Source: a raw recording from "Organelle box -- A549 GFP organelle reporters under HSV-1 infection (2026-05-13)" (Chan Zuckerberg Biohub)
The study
Live A549 human lung adenocarcinoma cells, each well carrying one GFP-tagged organelle marker, are left uninfected or given mCherry-tagged herpes simplex virus 1 (HSV-1) at MOI 3 and imaged on a spinning-disk confocal. The collection pairs organelle reporters with label-free phase, virus and DNA signals.

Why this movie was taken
It is one of 15 infected fields (well B5) with this marker; 8 uninfected fields come from well A5. Top left: GFP-tagged RPL36, a ribosome marker, as a maximum projection that may not span the cells' whole depth. Top right: label-free phase reconstructed from brightfield, one plane. Bottom left: the virus's mCherry, described as filling infected cells, one plane. Bottom right: Hoechst (DNA), one plane. There are 8 frames, at 0, 3, 6, 9, 12, 15, 18 and 21 h after virus was added; 0.352 µm per pixel. Cells can move, divide or detach unseen between frames. Fluorescence is shown with gamma 0.7 and fixed contrast, and the brightest parts can saturate. Bleaching, drift and focus are uncorrected. Fields of one well may overlap and are not independent replicates. The field was not chosen for what it shows.

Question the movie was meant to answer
Do the RPL36 signal, cell appearance, nuclei and viral mCherry change over 21 h after virus addition, and if so when and in which cells?

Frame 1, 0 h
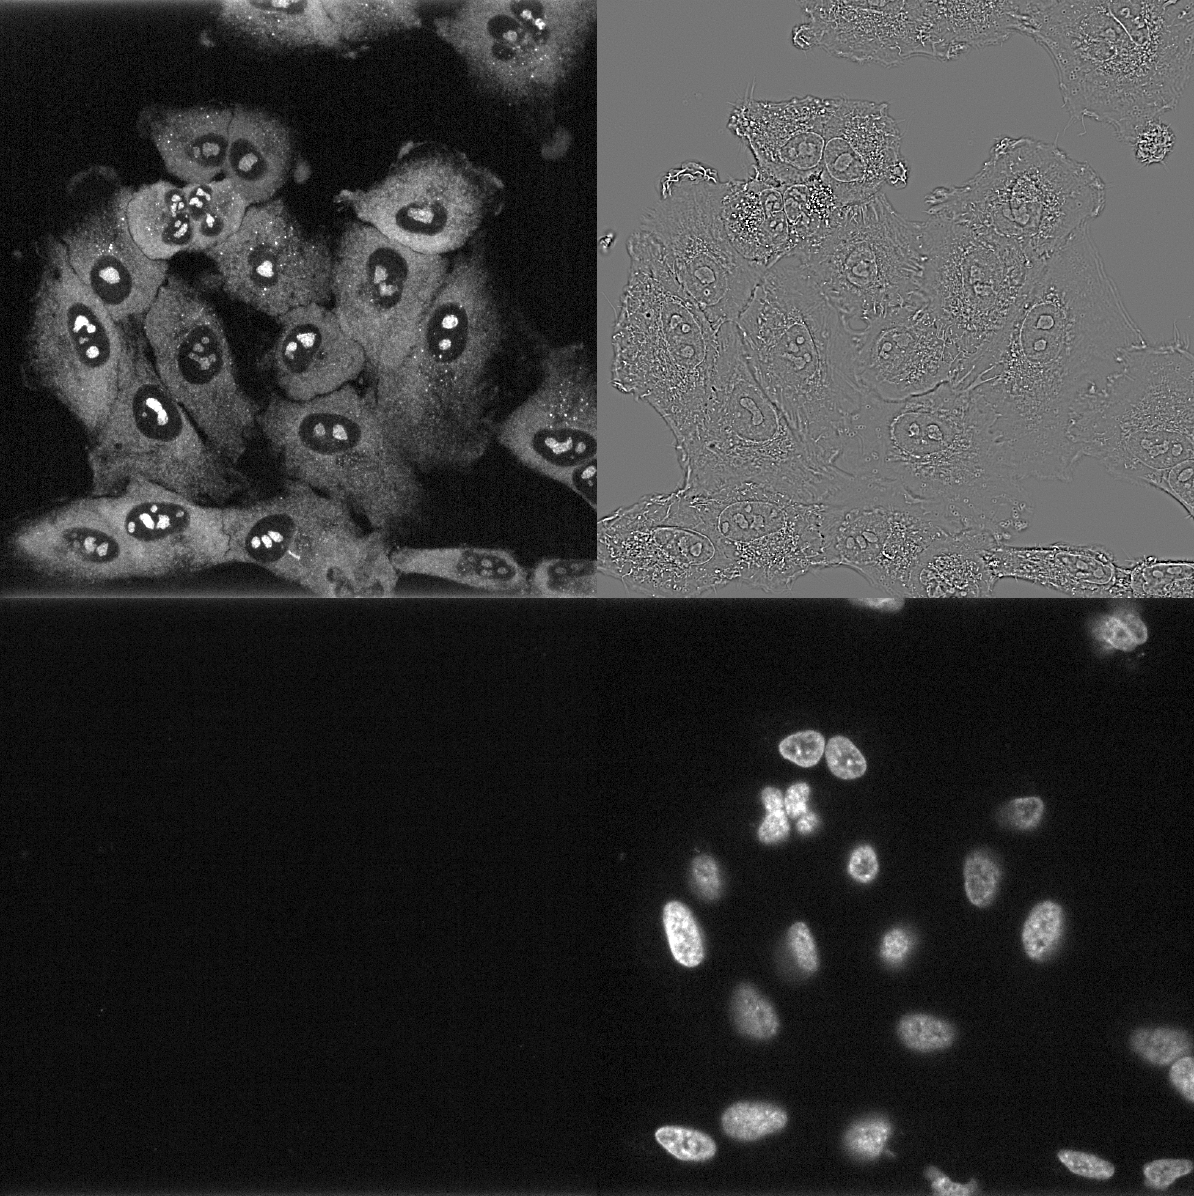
These A549 cells are making ribosomes steadily, and HSV-1 is about to compete for that machinery. RPL36, a large-subunit protein, is made in the cytoplasm, imported into the nucleus and built into pre-60S particles in the nucleolus, then exported to join translating ribosomes. The GFP signal marks both ends of that route: bright, compact nucleoli, a dark nucleoplasm and a diffuse cytoplasmic pool, consistent with low free nucleoplasmic protein and efficient export. Brightness varies between cells, probably reflecting reporter expression. Scattered cytoplasmic puncta and one rod beside a nucleus are unexplained, but at 0 h are unlikely to be viral effects.

The cells lie flat in a loose island with thin, spread margins; phase shows the same discrete nucleoli, and Hoechst shows mostly smooth oval nuclei with textured chromatin. One cluster of lobed nuclei belongs to two abutting cells, arranged as mirror images with a seam between them and granular cytoplasm on their far sides, so they are probably recent daughters of a division that left misshapen nuclei.

In other work, HSV-1 delivers its genome through nuclear pores, replicates in expanding nuclear compartments that displace chromatin, remodels nucleoli, and degrades host mRNA while using host ribosomes. No cell shows clear mCherry yet, as expected before viral gene expression; this cannot tell us which cells have taken up virus. The frame is therefore each cell's own baseline.

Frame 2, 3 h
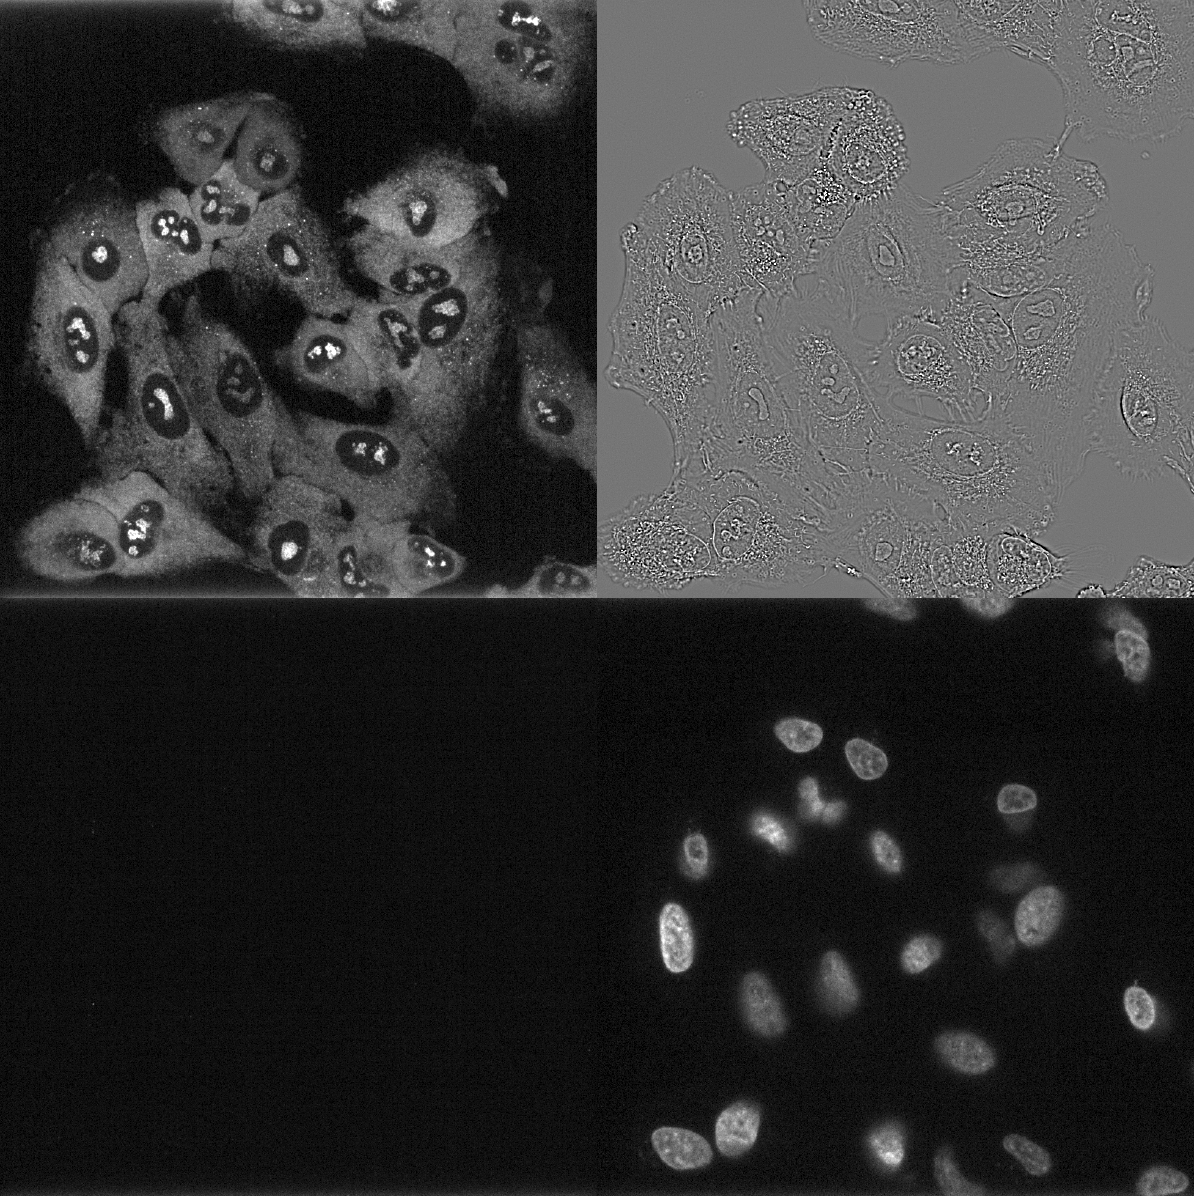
The cells are still making and exporting ribosomes normally at 3 h, and no viral expression is detectable. RPL36 remains concentrated in nucleoli, with a dark nucleoplasm and a filled cytoplasm, so there is no sign that assembly or export has stopped. Some nucleoli have changed from smooth lobes to several clumps, but unevenly between cells, so normal nucleolar remodelling or altered orientation explains this as well as early infection does.

The island is rearranging as cells crawl, and at least one cell has probably divided. Where one nucleus lay on the right of the island, two Hoechst-dim nuclei with irregular, multiple nucleoli now flank a neighbour, as expected when daughters rebuild nucleoli, although mitosis itself was not captured.

The pair with lobed nuclei is moving apart: a clear seam in the RPL36 signal separates the two cells, and one nucleus has straightened towards an oval while the other stays multilobed, as expected if recent daughters are completing their separation.

In other work, immediate-early HSV-1 genes are active by now; absent mCherry therefore does not exclude infection.

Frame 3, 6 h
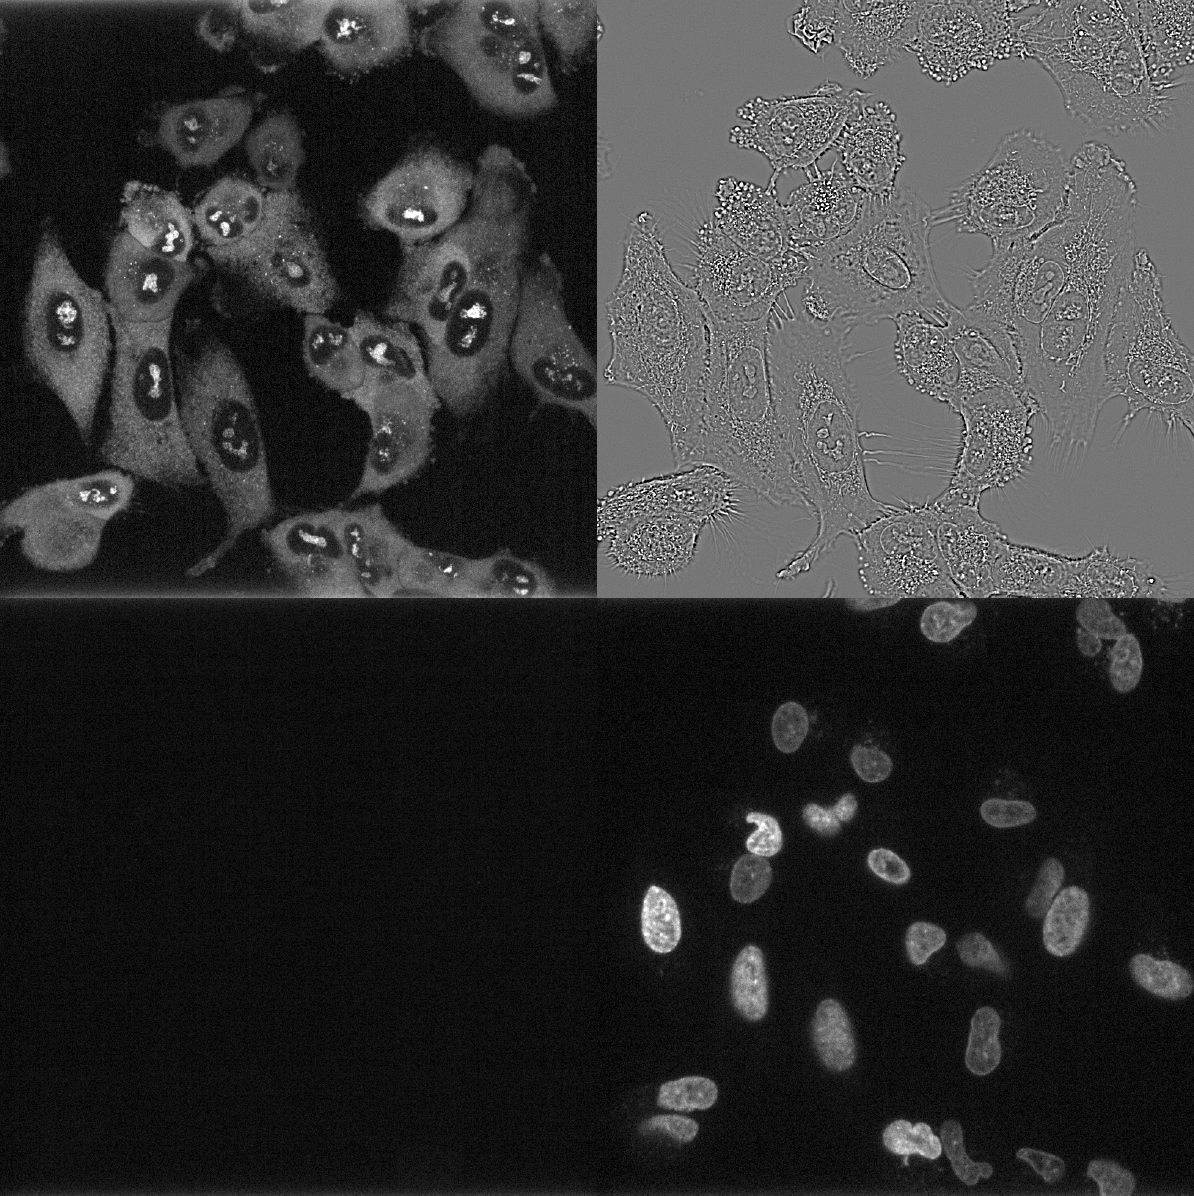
The cells are pulling in their margins and thickening while ribosome assembly mostly continues, and the first trace of viral expression has appeared in one cell. Broad, thin sheets that joined neighbours at 3 h have withdrawn, reducing the area the cells cover from about 59% to 50% of the field and opening gaps. Phase shows fine, spike-like fibres along many edges, probably retraction fibres left where adhesions held, and blebs on some rounded cells. Uninfected cells in another well, imaged the same way, kept spreading over these hours, so infection is a likelier cause than stress from imaging or Hoechst, although well differences are not excluded. In other work, the HSV-1 kinase US3 remodels actin [PMC13431605].

RPL36 still fills most nucleoli and leaves the nucleoplasm dark wherever overlying cytoplasm does not mask it in projection, so a general block in assembly or export is not evident. The exception is a lower-edge cell with barely detectable mCherry, a dim-centred Hoechst nucleus and only small RPL36 pieces; viral takeover is probably starting there.

Several nuclei are bent or pushed aside. The C-shaped one beside a bulging cytoplasm appears to belong to one of the lobed-nucleus daughters, whose sister, in a separate rounded cell, is still lobed, so its shape may be inherited rather than squeezed by contraction.

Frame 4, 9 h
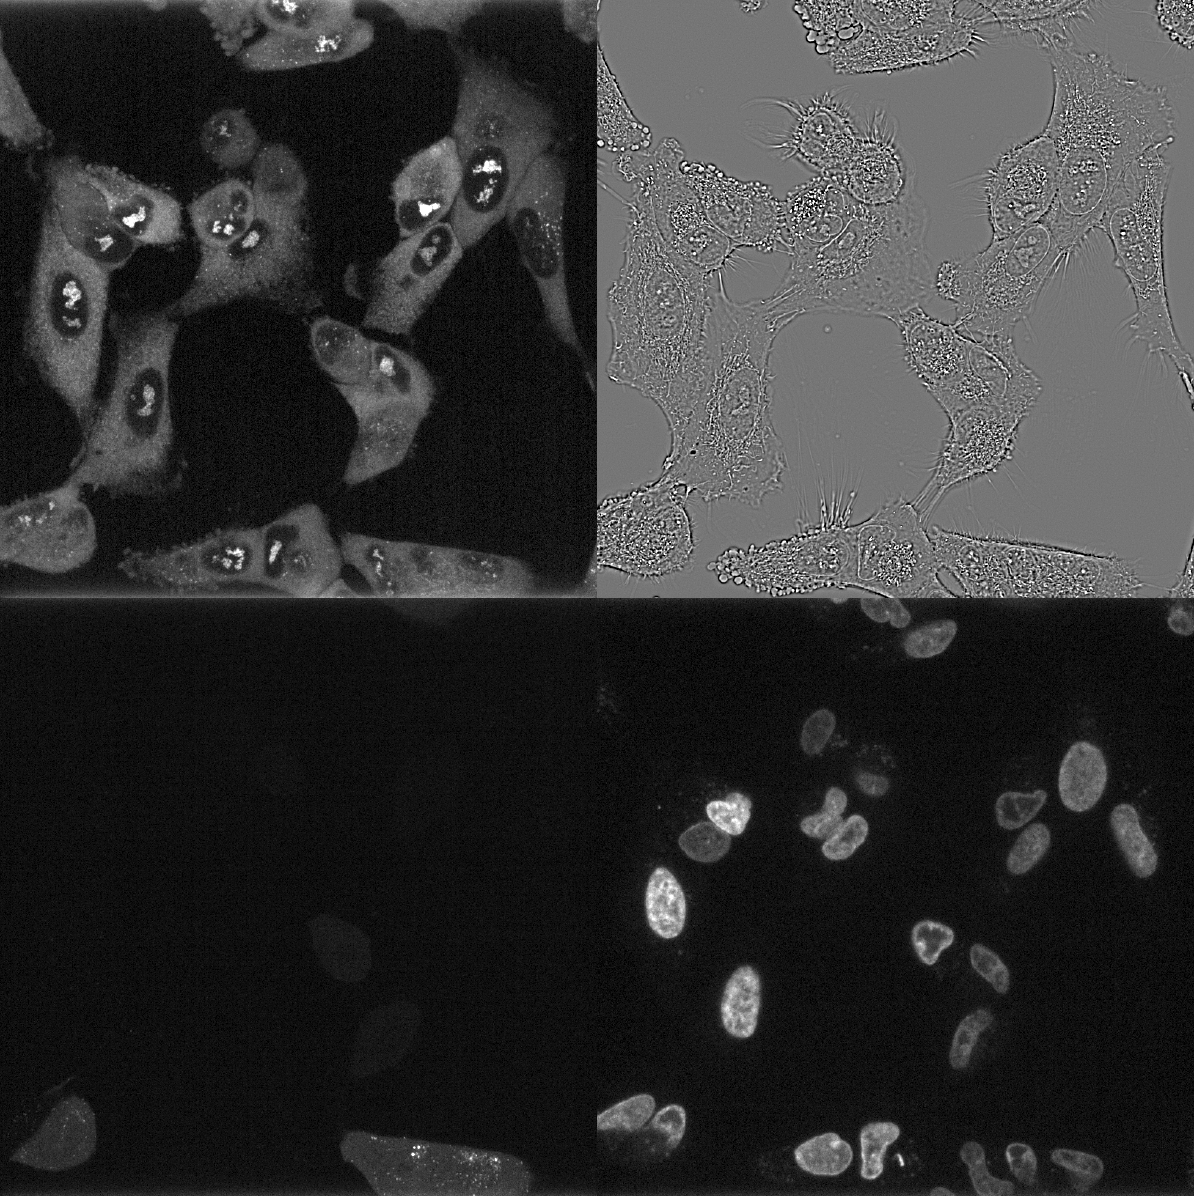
Viral gene expression is now clear, and some of the cells showing it are losing the nucleolar end of the ribosome route. mCherry faintly fills two neighbours in the central trio and is stronger at the lower edge, where one cell also holds unexplained bright granules. Those two neighbours have exchanged bright nucleolar RPL36 for diffuse signal and small specks, while the third, without clear mCherry, keeps a bright nucleolus. The small upper pair differs in the same way: the cell with a trace of mCherry has no bright nucleolus, while its mCherry-negative partner keeps one. Cytoplasmic RPL36 persists, so existing ribosomes probably remain while new assembly falters, perhaps through nucleolar disruption or reduced RPL36 supply. In other work, HSV-1 draws ribosome-assembly factors out of the nucleolus into nuclear chaperone aggregates [PMC12204162]. Overlying cytoplasm could hide some nucleoli.

Hoechst now outlines several nuclei as rims around dim interiors, especially in one mCherry-positive trio cell, consistent with viral replication compartments displacing chromatin.

The match is imperfect: brighter lower-edge cells retain nucleolar fragments, a trace-positive cell at the upper right keeps a bright nucleolus in its hollowing nucleus, and a mCherry-negative cell at the far right has mostly specks. Several mCherry-negative cells keep compact nucleoli; some are broadly spread, so retraction was not uniform across the field.

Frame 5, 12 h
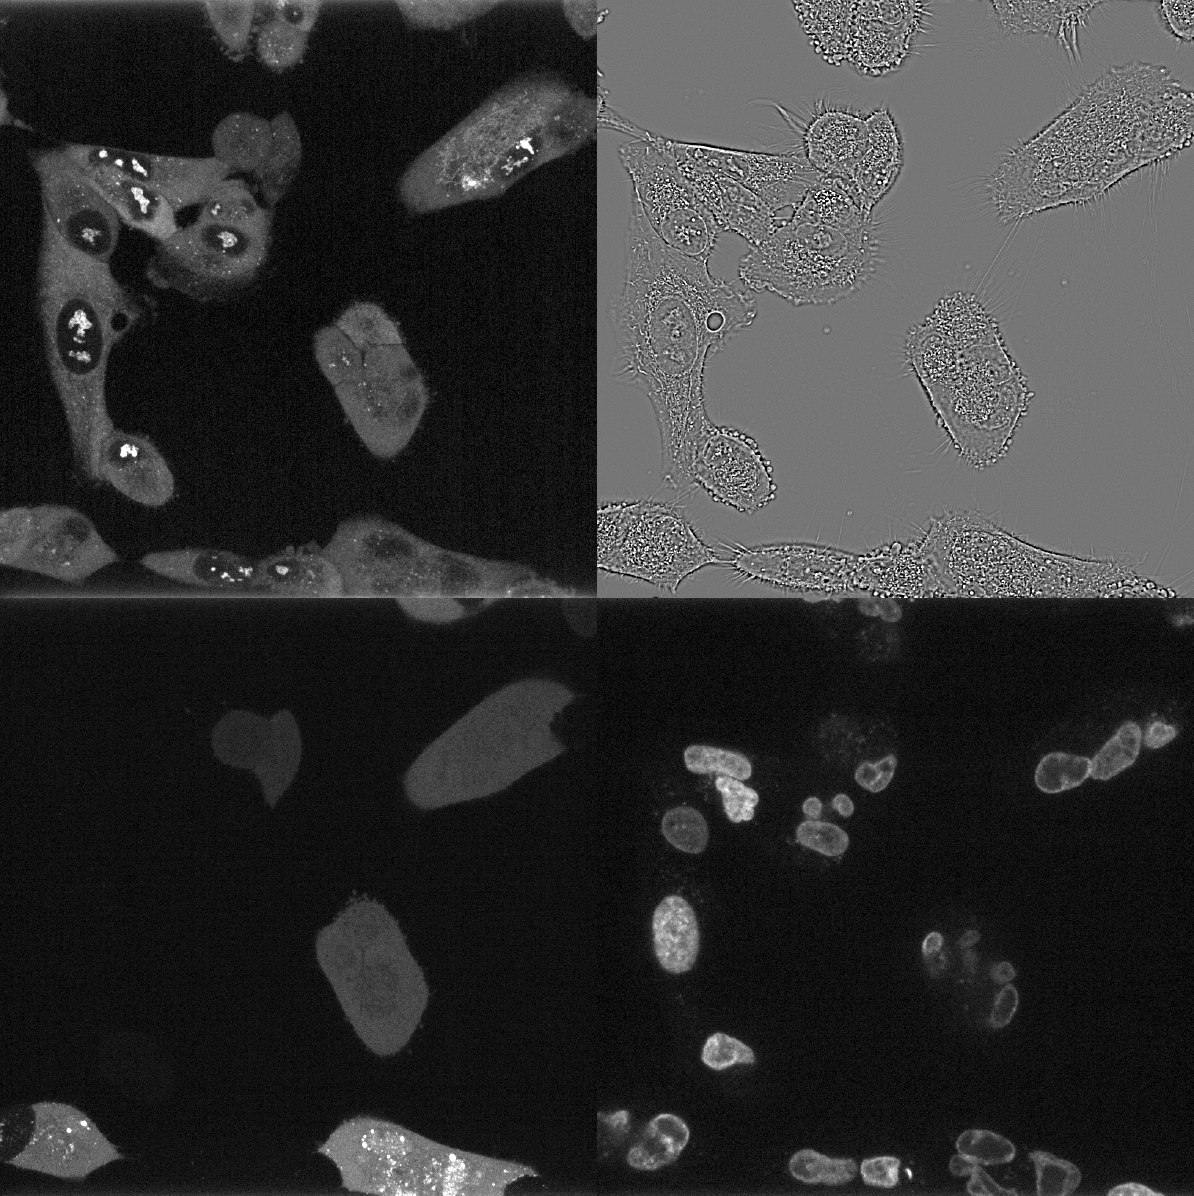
Viral expression has spread to more cells, and those cells are rounding up and progressively losing the nucleolar end of ribosome production. In the central trio, the third cell now carries mCherry and has lost the bright nucleolus it kept at 9 h, which supports nucleolar loss following infection. In the small upper pair both cells are now positive and show only diffuse RPL36. The large upper-right body has clear mCherry yet still holds bright nucleolar pieces, so expression can precede nucleolar loss; it also fills with fine RPL36 threads, whose nature is unknown. Cytoplasmic RPL36 persists, probably in long-lived ribosomes still available for viral translation.

In that body, at least two nuclei share even mCherry that stops sharply at a neighbour, so infected cells may be fusing. The trio's even mCherry fits too, but its visible seams argue against complete fusion.

The lower-edge cells are furthest along, with brighter mCherry and hollow Hoechst rims that fit expanded replication compartments. In one, mCherry spots line the edge of a hollow nucleus, so some of the granules are nuclear. The trio's faint, small nuclear rings may partly reflect thickening out of the imaged plane. Most left-hand cells are mCherry-negative and keep bright nucleoli; a rounded cell at the foot of the group has faint mCherry and still keeps its nucleolus.

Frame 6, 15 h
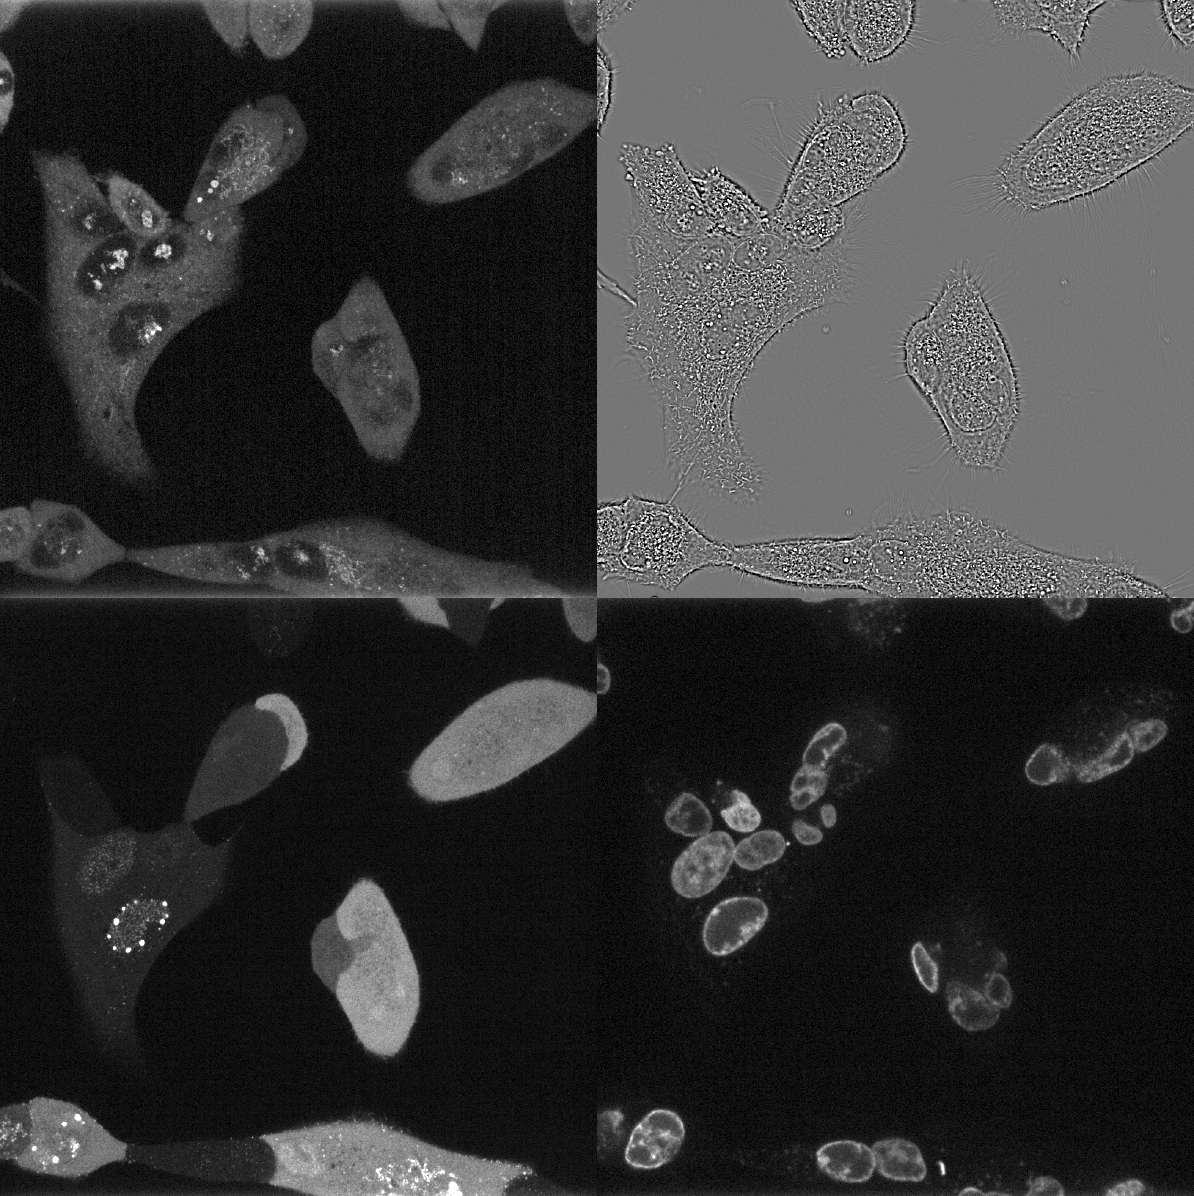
Viral expression is intensifying, and several infected cells now appear to share cytoplasm. In the upper-right body, nucleolar RPL36 has shrunk to small pieces, supporting nucleolar loss after expression begins. Its mCherry now covers the formerly negative notch with no visible boundary, although three nuclei remain, so fusion is more likely; independent infection is less easily excluded without membrane labelling. At the lower edge, a nucleus that lay outside the strongly expressing cell at 12 h, with a persistent Hoechst-bright rod beside it, now sits inside it with the rod, still holding a nucleolus, so that cell has probably fused with its neighbour. The adjoining mCherry-dim cell keeps a sharp border, a hollowing nucleus and nucleolar fragments.

The left-hand cells have become a broad sheet with clustered nuclei, continuous RPL36 and faint mCherry, probably another syncytium; an upper-left arm is dimmer and still bounded. One nucleus has a hollow interior, marginated chromatin, a displaced nucleolus and mCherry spots near its rim; another has finer spots. Replication compartments probably expanded there, but the spots' identity is unknown.

Sharp mCherry steps now divide the trio and upper pair, so their evenness at 12 h did not mean complete mixing. Thread-like RPL36 has left the upper-right body but appears in the upper pair and beside the newly incorporated lower-edge nucleus.

